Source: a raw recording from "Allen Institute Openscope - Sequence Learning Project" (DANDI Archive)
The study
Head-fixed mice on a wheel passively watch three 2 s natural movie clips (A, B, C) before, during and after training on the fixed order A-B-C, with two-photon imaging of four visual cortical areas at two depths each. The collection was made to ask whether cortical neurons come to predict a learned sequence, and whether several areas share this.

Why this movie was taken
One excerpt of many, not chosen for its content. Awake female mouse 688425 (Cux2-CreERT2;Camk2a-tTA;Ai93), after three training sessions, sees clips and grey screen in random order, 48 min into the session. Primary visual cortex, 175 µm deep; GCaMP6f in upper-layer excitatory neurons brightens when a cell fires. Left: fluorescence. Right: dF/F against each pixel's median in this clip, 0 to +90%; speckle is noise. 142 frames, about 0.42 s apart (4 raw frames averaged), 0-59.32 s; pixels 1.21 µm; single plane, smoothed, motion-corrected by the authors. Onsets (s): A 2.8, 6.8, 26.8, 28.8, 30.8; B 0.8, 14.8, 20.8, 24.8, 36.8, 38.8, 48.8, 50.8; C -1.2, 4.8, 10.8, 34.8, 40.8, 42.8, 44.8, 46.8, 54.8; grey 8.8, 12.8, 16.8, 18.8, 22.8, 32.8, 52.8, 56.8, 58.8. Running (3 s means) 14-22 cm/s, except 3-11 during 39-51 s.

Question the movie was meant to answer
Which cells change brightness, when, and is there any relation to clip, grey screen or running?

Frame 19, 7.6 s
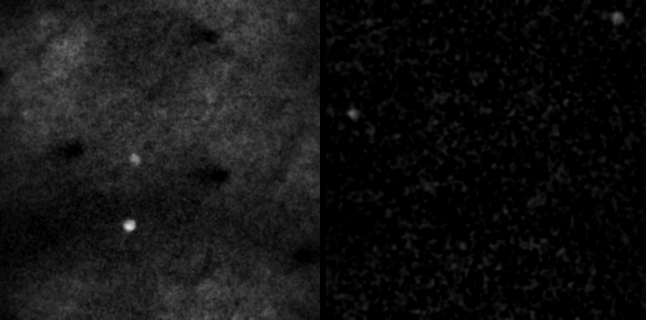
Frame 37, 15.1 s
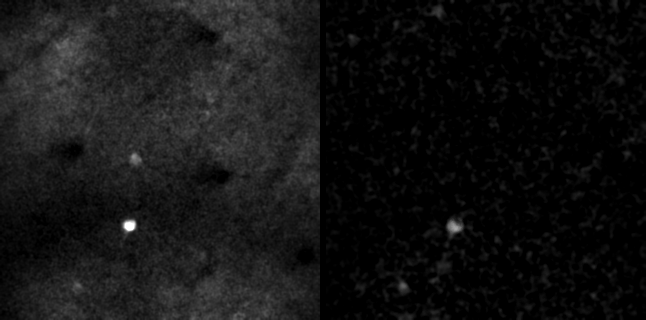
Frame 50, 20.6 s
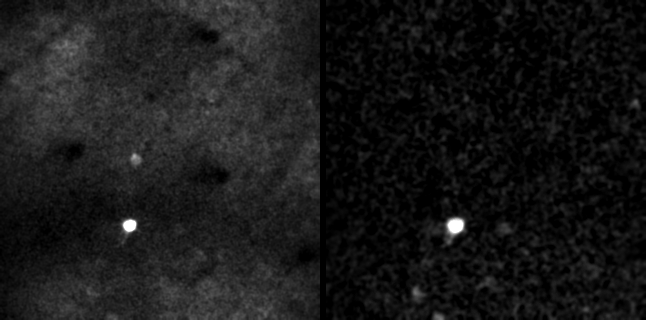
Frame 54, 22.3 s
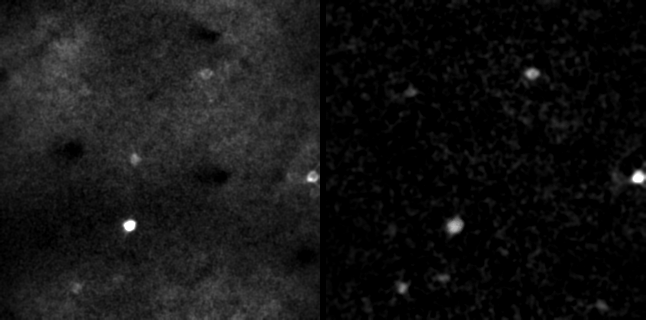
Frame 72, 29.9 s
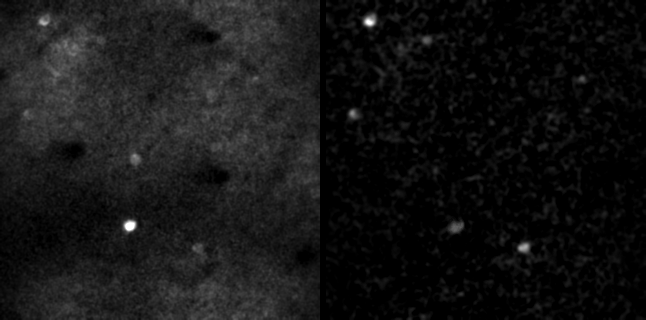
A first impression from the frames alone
One layer 2/3 neuron prefers grey, with variable latency and multi-second climbs across paired greys. Seen: while most neighbours fall silent in grey, this cell brightens, from near the switch (33-34 s) to almost 2 s after it (54.7 s). It climbs to its largest levels across the two paired greys (16.8-20.6 s and 56.8-59.3 s). The notes count rim rises above 10% in 14 of 40 grey frames against 7 of 102 clip frames. Established: contrast-suppressed cells exist in mouse V1, and GCaMP6f rises far faster than a 3 s climb, so firing probably continues. Inference: removal of clip-driven inhibition makes firing possible, while internal input sets when it bursts. That differs from a time-locked offset response. Atypical physiology from nuclear indicator is an alternative.

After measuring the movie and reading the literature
One visual neuron fires mainly during blank screens
In a mouse watching film clips and blank grey screens in random order, one unusually bright visual-cortex neuron was more active during blank screens (activity in 9 of 9, against 6 of 22 clips), and the same neuron leaned the same way, less reliably, in a one-minute recording three days earlier (5 of 8 against 7 of 23).

What cannot be settled comes first: inhibition, spikes, pupil and clip luminance were not available, so the mechanism proposed by the first reader is untested. The claim below concerns one cell in two one-minute excerpts.

Most upper-layer cells in this V1 field lean towards clips: 20 of 103 regions preferred clips and five preferred grey at p<0.01. The brightest, filled neuron is the strongest exception. Its core saturates the display, so I used its rim. It showed an input event in 9 of 9 greys and 6 of 22 clips, with mean drive 188 against 28 (p=0.0002). The result survives changes of rim, decay correction and lag. Flat surround, steady position and a flat bright neighbour argue against light leak, motion or bleaching. Averaging four frames cannot produce it.

Because the cell was picked after seeing this minute, the independent test was a recording of the same field three days earlier, aligned with correlation 0.91 outside the bright cells. Drive was again larger in grey, 177 against 48 (p=0.0006), and in a running-stratified shuffle (p=0.0014). In counts it was weaker: 5 of 8 greys and 7 of 23 clips. Two of the three failed greys came at slow running, too few to prove gating by state.

Two details change. Latency varies (mean 0.92, SD 0.50 s, 11 values), more than sampling allows (0.12 s), which speaks against a fixed offset response. But these times also fit random firing at a constant rate in grey (p=0.25), so no internal timing signal is needed. The climb is explained by a decay constant of 2.5-4.4 s; the second grey adds no consistent extra drive. The reader's frame counts did not reproduce, though the direction did.

The best explanation is a stimulus-inhibited, suppressed-by-contrast-like excitatory neuron. Luminance preference and state remain open. Over-expression probably explains the brightness and slow decay, but not the tie to the screen.

The dataset record does not report this, and one search found no paper on the dataset. The kind is known: PMC13496207 describes L2/3 excitatory cells inhibited by stimuli and rising through grey intervals, and suggests suppressed-by-contrast input; PMC12094227 shows STIM-OFF clusters; PMC5289925 shows stable suppression in active V1 cells. What remains new is a single-cell example with natural clips, found again after three days. The whole session with pupil and controlled luminance would decide what gates it.

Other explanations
1. Luminance or ON/OFF preference (about 15%). For: clip luminance unknown. Against: variable onset and similar drive for three clips.
2. Behavioural state as sole cause (about 10%). For: no grey fell in the slow-running period of the main movie; two slow-running greys failed in the earlier session; pupil unavailable. Against: running regressions and stratified shuffles; among greys, drive correlates with running in opposite directions in the two sessions (-0.48, n=9; +0.34, n=8).
3. Abnormal physiology of an over-expressing, nucleus-filled cell (about 8% for the preference; likely for the slow decay). For: baseline 4-5 times surround, decay 2.5-4.4 s. Against: tied to the screen in both excerpts; of the other filled cells measured, the neighbour is almost flat and only 1 of 4 in PM/AM prefers grey.
4. Offset response at a fixed delay of about 1 s (about 2%). For: mean 0.92 s, clustered near 1 s. Against: SD 0.50 s against 0.12 s from sampling, re-bursting in second greys.
5. Projection, averaging or excerpting: single plane, so no depth projection. Four-frame averaging blurs onset by about 0.4 s and cannot create a 2 s spread. Display clipping affects the core, and the rim at most about 5% of samples. The excerpt was not chosen for content, but the cell was chosen afterwards from a 1 min sample, so the main-movie p is optimistic; the earlier session is the independent test. dF/F against the clip median hides levels below it, so the left panel was used. Flat annulus, centroid SD 0.3 px and a flat filled neighbour argue against light leak, motion and bleaching.

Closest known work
Nearest: PMC13496207 (Sci Adv 2026; opened in passages). Same: passive awake mice, two-photon, L2/3 excitatory cells; a stimulus-inhibited 'ramp-up' class rising through grey intervals, 17-24% of VIS excitatory cells (43% with extended intervals), plateau after about 4 s; authors suggest suppressed-by-contrast input or state modulation. Differs: PM and VISa, brief audio-visual gratings, averaged ramps. Left as new here: one V1 cell, 2 s natural clips, single-event timing, found again three days later.
PMC12094227 (Sci Adv 2025; opened in passages). Same: visual-cortex STIM-OFF units suppressed by images and active in grey or omissions, one cluster step-like, one climbing. Differs: Neuropixels spikes, task with flashed images.
PMC7043888 (eLife 2020; opened in passages). Ramping in grey mainly in VIP cells, rare in excitatory cells. Here the driver line targets excitatory cells.
PMC5289925 (Cell Rep 2017; opened in passages). Persistently active V1 excitatory cells keep surround suppression over sessions (r=0.86, n=60). Differs: gratings, no blank preference.
PMC7591255 (eLife 2020; abstract only). VIP cells suppressed by most contrasts.

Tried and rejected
Soma-core trace: display-clipped, replaced by rim. 'Filled cells in general prefer grey': rejected; most show no effect and grey index does not rise with baseline (rho -0.25 to +0.04 over five movies). Control for the measure: it finds the visible opposite case, 20 of 103 main-movie ROIs clip-preferring at p<0.01 (about 1 expected) against 5 grey-preferring, the target strongest. Both-session preference: 5 of 191 positions clip-preferring at z<-2, 2 of 191 grey-preferring at z>2, the target and a weak cell at (261,100) whose trace partly follows neuropil. AM cell (175,292): large rises in 4 of 6 grey epochs, but also in clips at about 16, 42 and 59 s, only suggestive. Running as the cause: not supported. True ramp in firing across paired greys: not supported (second grey larger in 2 of 4 pairs, one truncated).

